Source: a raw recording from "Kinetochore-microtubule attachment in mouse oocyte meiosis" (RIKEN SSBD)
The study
The authors ask how kinetochore-microtubule attachment stability is regulated during meiosis I in mouse oocytes, considering bivalent stretching, Aurora B/C kinase, PP2A-B56 phosphatase, Cdk1 and BubR1.

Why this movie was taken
It is one of a set of oocytes expressing mEGFP-BubR1, wild type or a mutant (the archive names 3A), collected to compare these forms. Which form this oocyte had is not recorded; the meaning of "CAD" in the file name is not explained. Left panel: confocal fluorescence, maximum projection of 17 planes 1.5 µm apart; green is mEGFP-BubR1, magenta is H2B-mCherry (chromosomes). Right panel: transmitted light, middle plane only. Field 30 µm, 0.068 µm per pixel; 65 frames about 15 min apart, 0 to 958.5 min. The stage at the first frame is not recorded and no treatment time is given. 18 frames are missing and black. Whole-field jumps are probably microscope re-centring. Images are smoothed, gamma 0.8, with one fixed contrast per channel, so a weak channel may show mostly background; bleaching is uncorrected. The projection hides depth.

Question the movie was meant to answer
Where is the tagged BubR1 over time, and how do the chromosomes behave in an oocyte expressing it?

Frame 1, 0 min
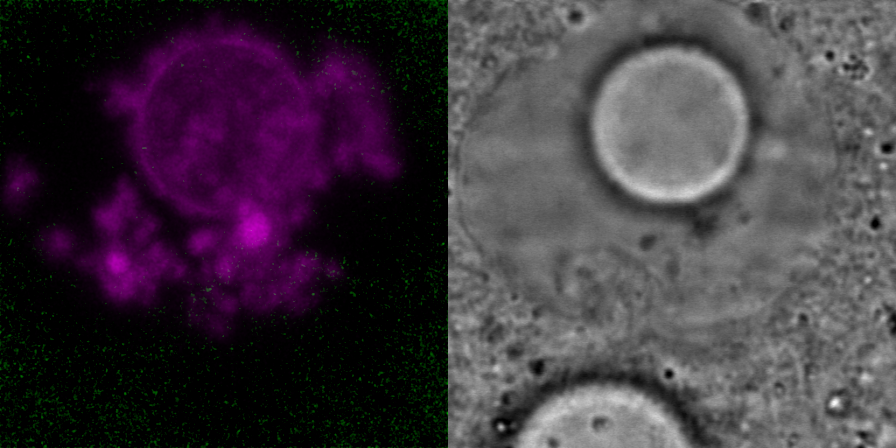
This mouse oocyte is still arrested in prophase I, with its nucleus (the germinal vesicle) intact: a smooth envelope about 25 µm across separates clear nucleoplasm from granular cytoplasm, around a nucleolus of about 10 µm. H2B-mCherry shows chromatin that has not yet resolved into separate bivalents. Some rims the nucleolus and the rest spreads in diffuse clumps, with brighter foci that are probably pericentromeric heterochromatin. In other mouse oocytes, a chromatin rim around the nucleolus goes with competence to resume meiosis. The second sphere, in the cytoplasm outside the envelope, may be an oil droplet left by microinjection.

When Cdk1 activity rises, the envelope normally breaks down, bivalents condense, and a spindle assembles without centrosomes over several hours. Kinetochores make and correct many attachments before homologs separate and a polar body is extruded. Aurora B/C destabilises attachments by phosphorylating kinetochore proteins; PP2A-B56, which BubR1 can recruit, opposes it. BubR1 also helps the spindle checkpoint restrain the APC/C.

The movie asks where this mEGFP-BubR1, wild type or mutant, goes and how the chromosomes behave with it. No localised mEGFP-BubR1 rises above scattered noise, in nucleus or cytoplasm. Expression may still be low, or the protein too dilute to detect before kinetochores concentrate it.

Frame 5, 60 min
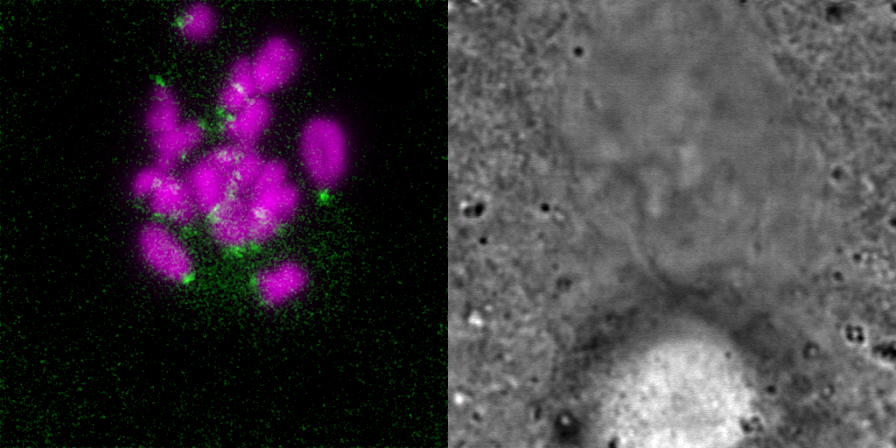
The oocyte has resumed meiosis and reached early prometaphase I. By 30 min it had lost its nucleolus and smooth nuclear envelope, and its chromatin had drawn into a tangle of thick threads; by 60 min these had condensed into compact bivalents, with the outlying ones separate and the central ones still packed together. Rising Cdk1 activity, with condensin, probably drives this. An organelle-poor zone still marks the former nucleus. The bivalents lie variously oriented, with no plate, as expected before a bipolar spindle forms, though the microtubules are unlabelled.

mEGFP-BubR1 was a diffuse haze around the chromatin at 30 min and now also forms foci, clearest at the tips of the outlying bivalents. Mouse chromosomes are telocentric, so these tips are where kinetochores sit. In other cells, Mps1 phosphorylation of KNL1 recruits Bub1 and then BubR1 to kinetochores lacking stable attachments. This form therefore retains kinetochore targeting, but that alone shows neither which form it is nor whether it brings PP2A-B56.

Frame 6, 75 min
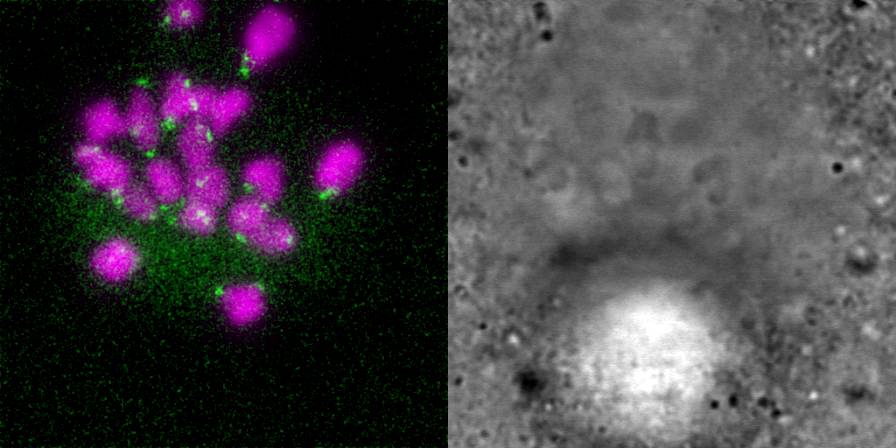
The oocyte is still in early prometaphase I, and its bivalents are finishing individualisation. The central ones, packed together at 60 min, now lie apart as short, rounded bodies, with close to the expected 20 countable despite overlap in the projection. Continued condensin-driven compaction probably contributes, as may early microtubules pushing chromosomes apart. There is no plate or shared axis.

mEGFP-BubR1 now marks kinetochores on many more bivalents, and at least one bivalent carries foci at opposite ends, as expected for two homologous kinetochores facing away from each other. The persistent signal fits kinetochores that lack mature, stable attachments, though BubR1 does not measure attachment directly.

The diffuse BubR1 haze has strengthened on one side of the cluster, with bivalents bordering it. It could be protein associated with a forming microtubule mass, but without a tubulin marker that is a guess.

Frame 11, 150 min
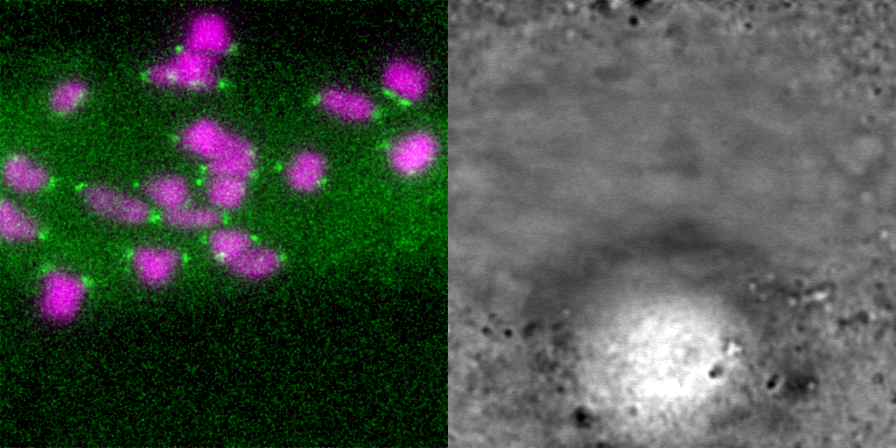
The oocyte is in mid-prometaphase I, and a bipolar spindle has probably formed and is elongating. Bivalents that were clustered at 75 min now spread along a broad band, and several have turned their long axes roughly along it. mEGFP-BubR1 foci sit at opposite ends of these bivalents, some just beyond the chromatin, and a few bivalents look drawn out. This suggests that homologous kinetochores are being pulled toward opposite poles while chiasmata hold the homologs together. Others remain tilted, and there is no plate, so alignment is incomplete.

BubR1 remains on most visible kinetochores despite this apparent tension. In other mouse oocytes, stable attachments mature late, as PP2A-B56 gradually overcomes Aurora B/C, but neither activity is reported here.

The BubR1 haze has strengthened and extended into the same band, matching a widened organelle-poor zone. That supports the earlier guess of a microtubule mass, although soluble protein filling space without organelles, plus continued expression, could also explain it.

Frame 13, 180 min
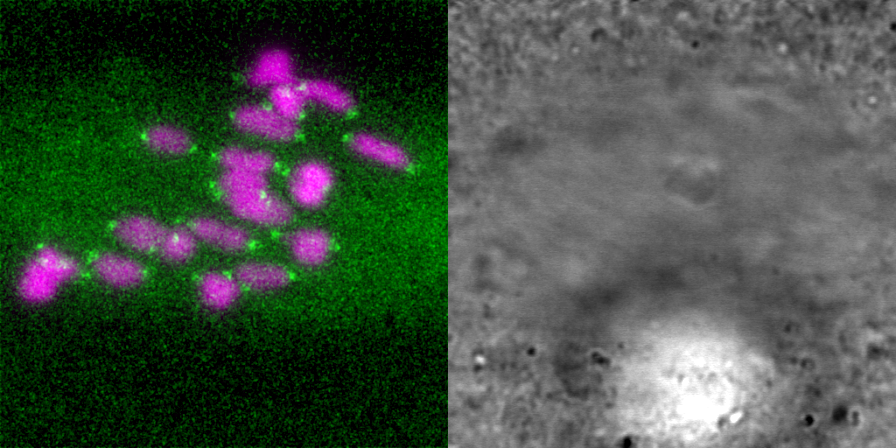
The oocyte is moving from mid-prometaphase toward alignment: its bivalents are congressing, probably on a bipolar spindle. Those strung along the whole band at 150 min have mostly drawn toward its middle by 180 min, leaving mEGFP-BubR1 haze largely free of chromosomes on one side. This is a change in spacing between bivalents, so re-centring cannot explain it all. They do not yet form a plate, and a small group still lags toward one end.

More bivalents are now elongated roughly along the band, with BubR1 foci at or just beyond both tips, which strengthens the case for bipolar pulling. Rounder ones may be unstretched or seen nearly end-on. Lateral sliding along microtubules and early biorientation could both drive the gathering.

BubR1 remains at kinetochores without an obvious drop, so stretching has not yet stripped it off. That fits immature attachments, but continued expression of the tagged protein could help sustain the signal.

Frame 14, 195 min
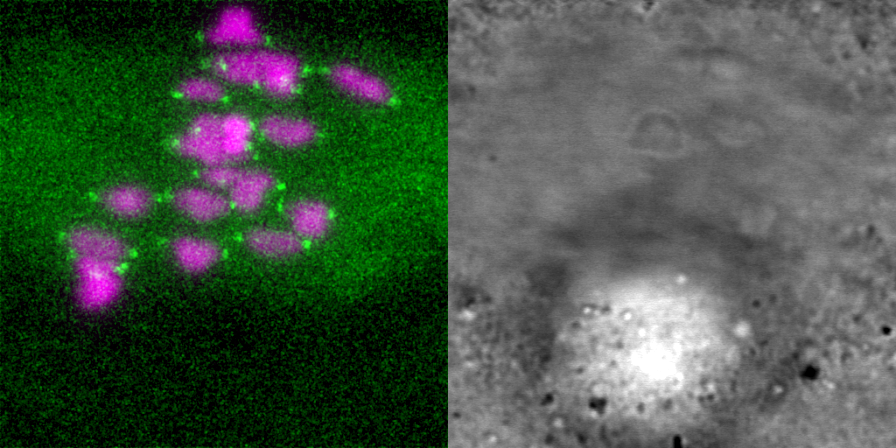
The bivalents are congressing toward the middle of the probable spindle, but they remain a loose group as broad along its axis as across it, about 21 µm each way counting outliers. The group lagging toward one end at 180 min has closed most of its gap, probably moving several µm relative to its neighbours. An isolated bivalent on that side also seems to have joined the main group, though 15 min between frames makes individual matches uncertain. Most bivalents now form a ragged column, with chromosome-poor mEGFP-BubR1 haze on both sides, as expected for an equator between two poles.

Many bivalents point along that axis with BubR1 foci at opposite tips, so biorientation is probably helping to centre them, alongside sliding on microtubules. One stretched bivalent stays well off the column, yet carries foci at both ends: apparent bipolar pulling has not guaranteed alignment.

BubR1 persists on both central and outlying kinetochores. Congression therefore is not accompanied by obvious BubR1 loss, consistent with attachments still maturing.

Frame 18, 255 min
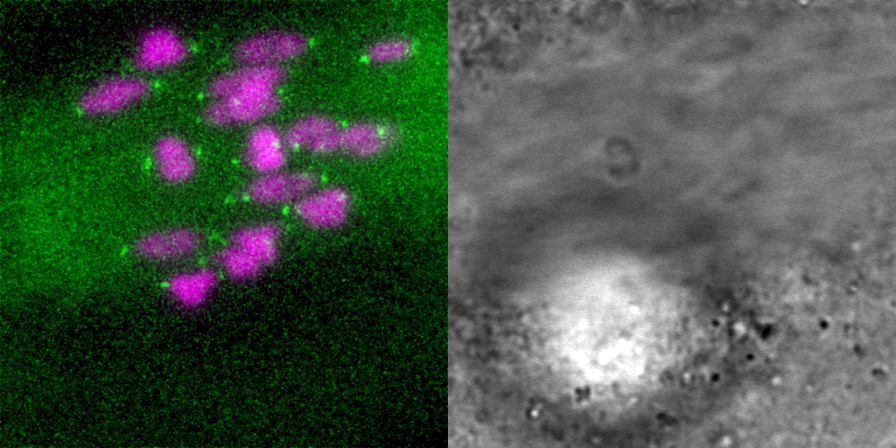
The oocyte remains in prometaphase I: many bivalents appear bioriented, but they have not settled into a plate. The ragged column first tightened, from about 21 µm along the spindle axis at 195 min to 19 µm at 210–225 min, then loosened to about 23 µm by 255 min. Several bivalents now lie apart from the main group on one side, and a stretched one sits well off on the other. Bivalents changed neighbours between frames, suggesting that pole-directed pulling and microtubule-based pushing are not yet balanced stably.

The long axes of most bivalents have tilted together by about 20°, as has the mEGFP-BubR1 haze. This suggests that a common spindle turned, and faint parallel striations in the organelle-poor zone support its presence.

BubR1 foci persist at opposite ends of many bivalents, some separated slightly from the chromatin, as pulling would produce. The brightest have lost less than a tenth of their signal since 195 min, though weaker foci have dimmed by about a fifth. That could be early loss as attachments mature, or bleaching or depth; kinetochores clearly retain BubR1.

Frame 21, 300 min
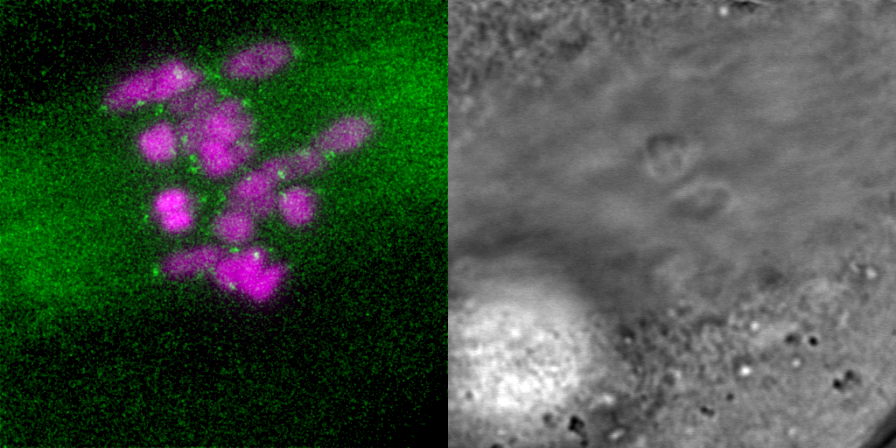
The oocyte is still in prometaphase I, but its bivalents have resumed congressing. Between 255 and 285 min they drew into a narrower column, shrinking their spread along the probable spindle axis from about 23 to 17 µm, and by 300 min had gained little more. Chromosome-poor mEGFP-BubR1 haze flanks them on both sides, as expected of two half-spindles, and is now clearly brighter there than among the bivalents. At least two elongated bivalents still lie off the column, so alignment is fluctuating rather than locked, probably because attachments continue to be released and remade.

Small BubR1 foci persist at the tips of several stretched bivalents and among the crowded central ones. They have dimmed by about a quarter since 255 min, but the haze among the bivalents fell by a similar fraction, so loss specific to kinetochores is not shown; bleaching or depth could contribute.

The chromosome group has also moved roughly 4–5 µm relative to the neighbouring cytoplasmic sphere, and cell edge has entered the field, beside the spindle's flank rather than beyond a pole. This could be early spindle migration, which in other mouse oocytes depends on actin, but movement of the sphere could contribute.

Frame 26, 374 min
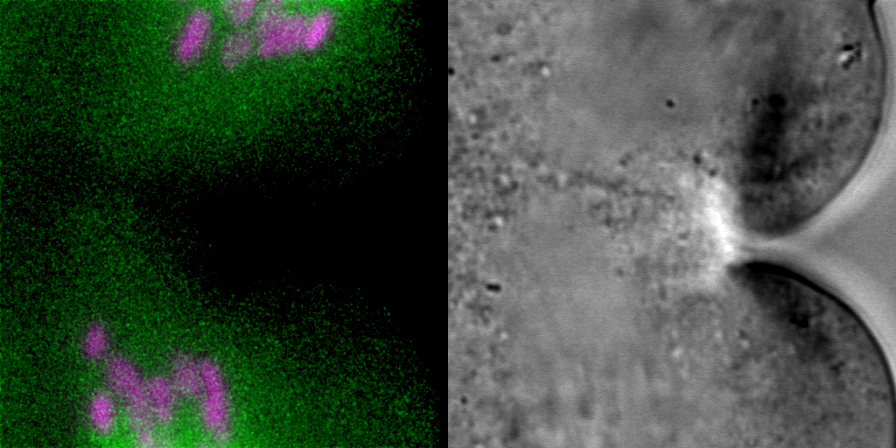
Between 329 and 374 min the oocyte entered anaphase I and began dividing: its chromosomes now form two groups about 17 µm apart at their facing edges, and the cortex has furrowed deeply between them. Separase probably cut arm cohesin after APC/C activation, releasing the chiasmata, but the missing frames hide the onset. Before that, alignment improved: the bivalents turned more parallel, and their spread along the spindle axis shrank from about 17 µm at 300 min to 13 µm at 329 min, still short of a tight plate.

mEGFP-BubR1 foci still marked many kinetochores at 329 min; none is clear at 374 min, although diffuse BubR1 remains. That selective loss fits checkpoint silencing and falling Cdk1 activity better than bleaching.

The visible gap holds no lagging chromosome, but both groups leave the field, so equal segregation cannot be judged. The cortex beside the spindle's flank at 300–329 min is probably the one that furrowed, dividing two broad lobes. In other mouse oocytes, a spindle lying along the cortex furrows from the near membrane and divides almost symmetrically unless it migrates and protrudes after anaphase onset (PMC6168559), so the polar body could be unusually large.

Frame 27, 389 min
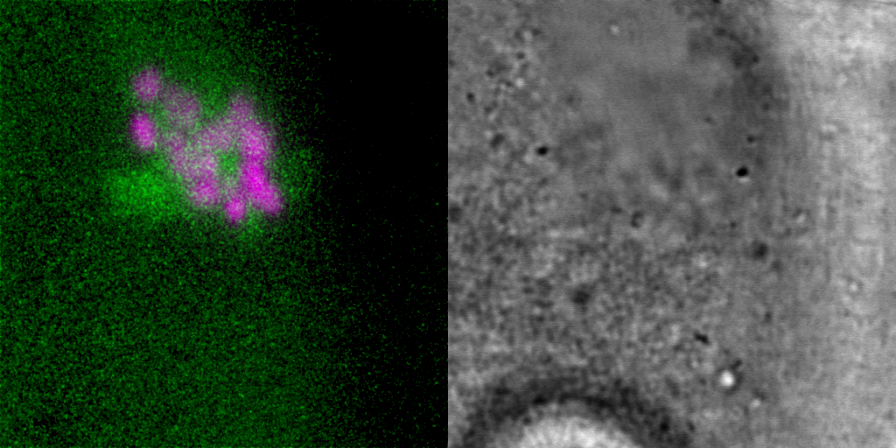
The oocyte is probably in late anaphase or telophase I, with one separated chromosome set gathering into a compact group. The field has jumped since 374 min and now frames one set, about 10–11 µm across. Its pair of outlying bodies and dense opposite flank resemble the set previously cut off below the furrow, so it is probably that one, now seen more fully. Neither furrow nor partner set is visible, so completion of cytokinesis and equal segregation remain untested, and this set cannot be assigned to egg or polar body.

The chromosomes remain condensed, with no nuclear envelope evident. Mouse oocytes normally enter meiosis II without an interphase, as Cdk1 activity recovers, but this frame is too early to show that.

mEGFP-BubR1 still forms no clear kinetochore foci, extending the loss seen at 374 min. A broader diffuse patch borders the chromosomes; it could be protein in spindle remnants or organelle-poor cytoplasm, and is not kinetochore re-recruitment.

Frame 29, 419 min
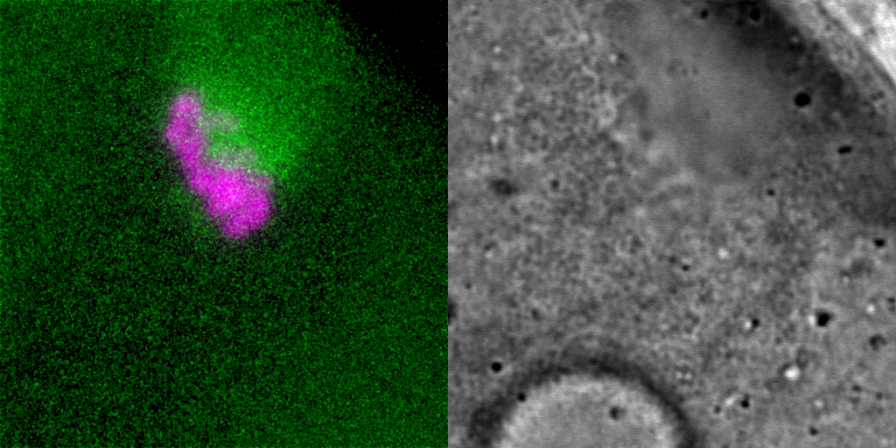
The separated chromosome set is completing telophase I packing. By 404 min, individual bodies, including the outlying pair seen at 389 min, had been drawn into a curved bar. By 419 min it was almost continuous, about 11 µm long and 3–4 µm thick. Part of this apparent thinning could be rotation, but the bodies have also merged. The chromatin remains condensed and shows no nuclear envelope, which is compatible with going to meiosis II without an interphase, though not proof of it.

mEGFP-BubR1 haze now concentrates on one face of the bar, within an organelle-poor zone extending toward the cortex. The patch on the opposite face shrank by 404 min, leaving only a small remnant. The main haze lies on the side where the partner set was probably last seen, so it may fill the central spindle region while the outer, pole-side spindle shrinks; without tubulin, that is a guess.

Kinetochore foci remain absent, so BubR1 has not been re-recruited. Neither furrow nor partner set is visible, leaving cytokinesis unresolved.

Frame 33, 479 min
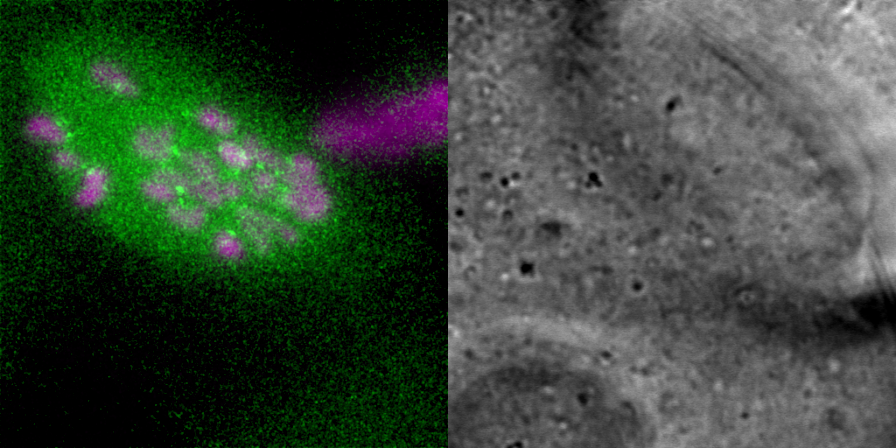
The separated chromosome set has gone directly into meiosis II and now appears to be in prometaphase II. The telophase bar still held together at 449 min, then loosened into individual condensed bodies by 464 min. These spread from about 14 to 20 µm along the long axis by 479 min. No nuclear envelope or decondensation is visible, so renewed Cdk1 activity probably restarted division without an interphase.

mEGFP-BubR1 returned to the chromosomes by 449 min, while they were still packed, and foci strengthen on or beside many of them by 479 min. Re-recruitment therefore preceded dispersal, as expected if sister kinetochores have lost stable attachments and checkpoint signalling has resumed.

BubR1 haze was still concentrated on one face of the bar at 449 min, with only a small patch on the other. By 464 min it encircled the chromosomes, and it now surrounds them in a long ellipse, probably a reforming spindle region.

An unresolved H2B-mCherry-channel signal, faint at the field edge at 464 min, now lies near the cortex. It could be partner-set or polar-body chromatin, or autofluorescent debris.

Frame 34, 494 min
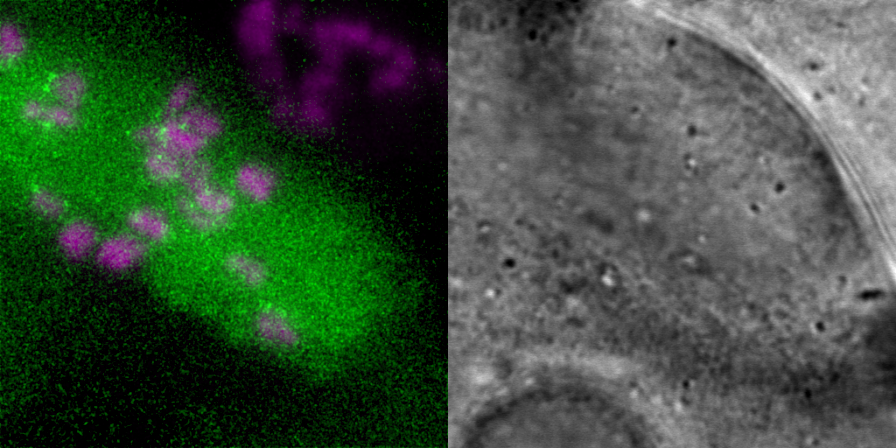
The meiosis II chromosomes are still in prometaphase, scattering farther along a region that is probably an elongating spindle. Their outermost bodies are now about 26 µm apart, up from 20 µm at 479 min, with one at the field edge, so this is a minimum. Many of the rest form a ragged group across the middle, leaving a broad, nearly chromosome-free mEGFP-BubR1 lobe on one side. The lobe matches organelle-poor cytoplasm beside the cortex. Congression may be starting, but outliers at both ends show that pulling is not yet balanced.

Kinetochore BubR1 foci remain about as bright as at 479 min and stand out similarly from the haze, on grouped chromosomes and outliers alike. That fits attachments that are still immature and checkpoint signalling that continues.

The smooth H2B-mCherry signal has resolved into looping strands about 12 µm across, along or just outside the cortex, where BubR1 falls almost to background. This favours chromatin outside the egg's cytoplasm, perhaps the partner set in a polar body, over debris, although neither its identity nor its depth is established.

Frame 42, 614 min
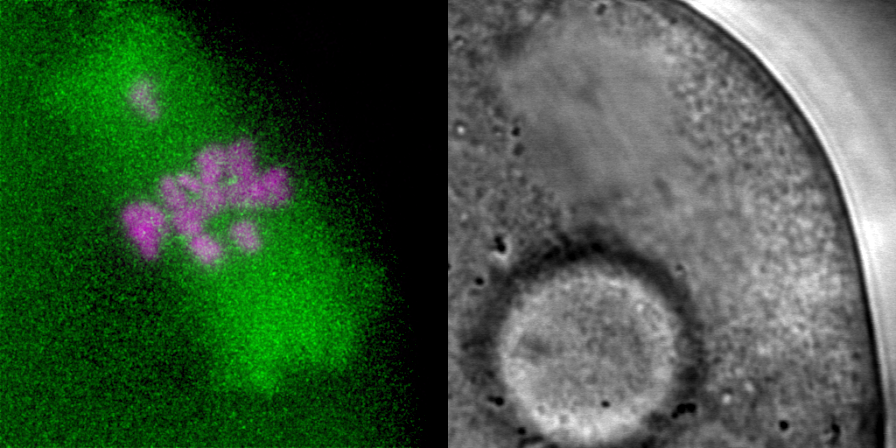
The meiosis II chromosomes have congressed, and the egg is now in late prometaphase or an imperfect metaphase II. Outliers on one side joined the main group by 509 min and most on the other by 539 min. The group has since stayed a loose plate, now about 11–12 µm wide, with mEGFP-BubR1 haze filling a lobe on each side, as expected of two half-spindles lying roughly parallel to the nearby cortex. One chromosome, probably the same one, hovered 4–6 µm from the group's centre at 554–569 min, then reached about 8 µm by 614 min, so its pulling forces remain unbalanced.

Kinetochore BubR1 foci faded gradually from 509 min and sank into the noise by about 600 min, even on the outlier. This fits attachments maturing: in other mouse eggs, stable attachments form by the end of prometaphase II, although over a fifth are aberrant (PMC6680117). Haze, bleaching or depth could hide weak foci. Anaphase has not started; mouse eggs normally wait here because Emi2 inhibits the APC/C.

The other chromatin changed outline from frame to frame, showed only small separate bodies at 569 min and left view by 614 min, moving independently of this spindle, as a separate polar body could.

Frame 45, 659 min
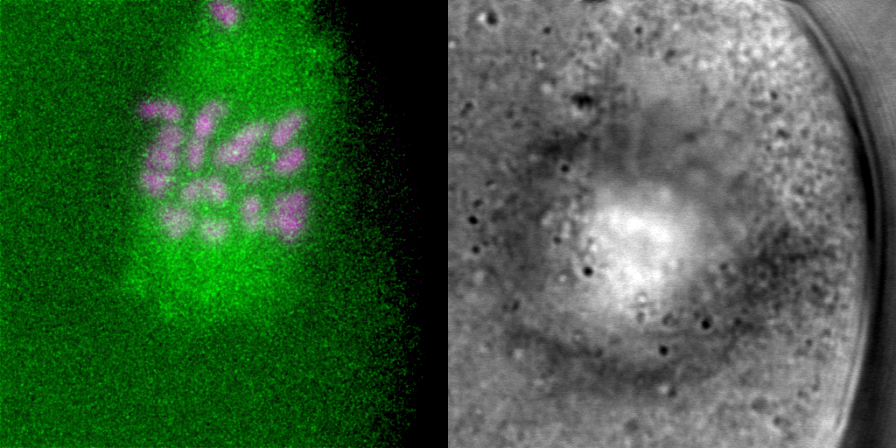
The egg is still in meiosis II without anaphase onset, and its imperfect plate has opened rather than tightened. Its chromosomes, crowded at 614 min, began separating by 629 min and now lie as about 16 or 17 distinguishable bodies, loosely filling about 11 by 9.5 µm. They do not form two separating sets. Part of this opening is probably the spindle tilting in depth and showing its plate more face-on: the mEGFP-BubR1 lobe opposite the outlier has shortened from about 9 to 6 µm as the axis swung, and the neighbouring sphere has left focus. Real loosening of alignment could also contribute.

Tilt alone would not explain the outlier, now about 10–11 µm from the group's centre, up from 8 µm. It probably remains drawn toward one pole, perhaps by unbalanced attachment.

No kinetochore BubR1 foci are clear, even now that chromosomes are less crowded, making masking by overlap less likely; haze and bleaching remain possible. Continued arrest is expected with Emi2, even without strong checkpoint signalling.

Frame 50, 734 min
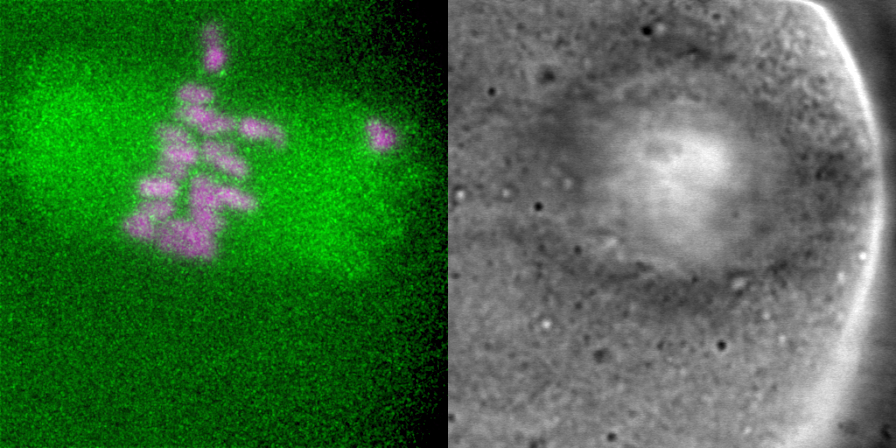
The egg remains in meiosis II without anaphase onset, but its spindle has turned roughly 90° relative to the visible cortex. The mEGFP-BubR1 lobes lay parallel to the cortex at 659 min, turned about 16° by 689 min and faster after that, and now sit with one lobe facing it. In other mouse eggs, an actin-dependent mechanism keeps this spindle parallel to the cortex until fertilisation (PMC8448345), so anchoring may be weak here. The cause is not settled, however: a round egg can roll without changing its outline, the neighbouring sphere now overlies the plate out of focus, and cortex above or below the spindle is unseen.

The outlying chromosome turned with the spindle and stays near the same pole, now the cortex-facing one, about 13 µm from the group. That supports persistent one-sided pulling.

The chromosomes looked ring-like at 704 min and now form a ragged, narrower column. The lobe opposite the outlier has lengthened again, from about 6 to 9 µm. Both support tilt as a major cause of the earlier opening, though one body still sits beyond the column's end. Kinetochore BubR1 foci remain unclear.

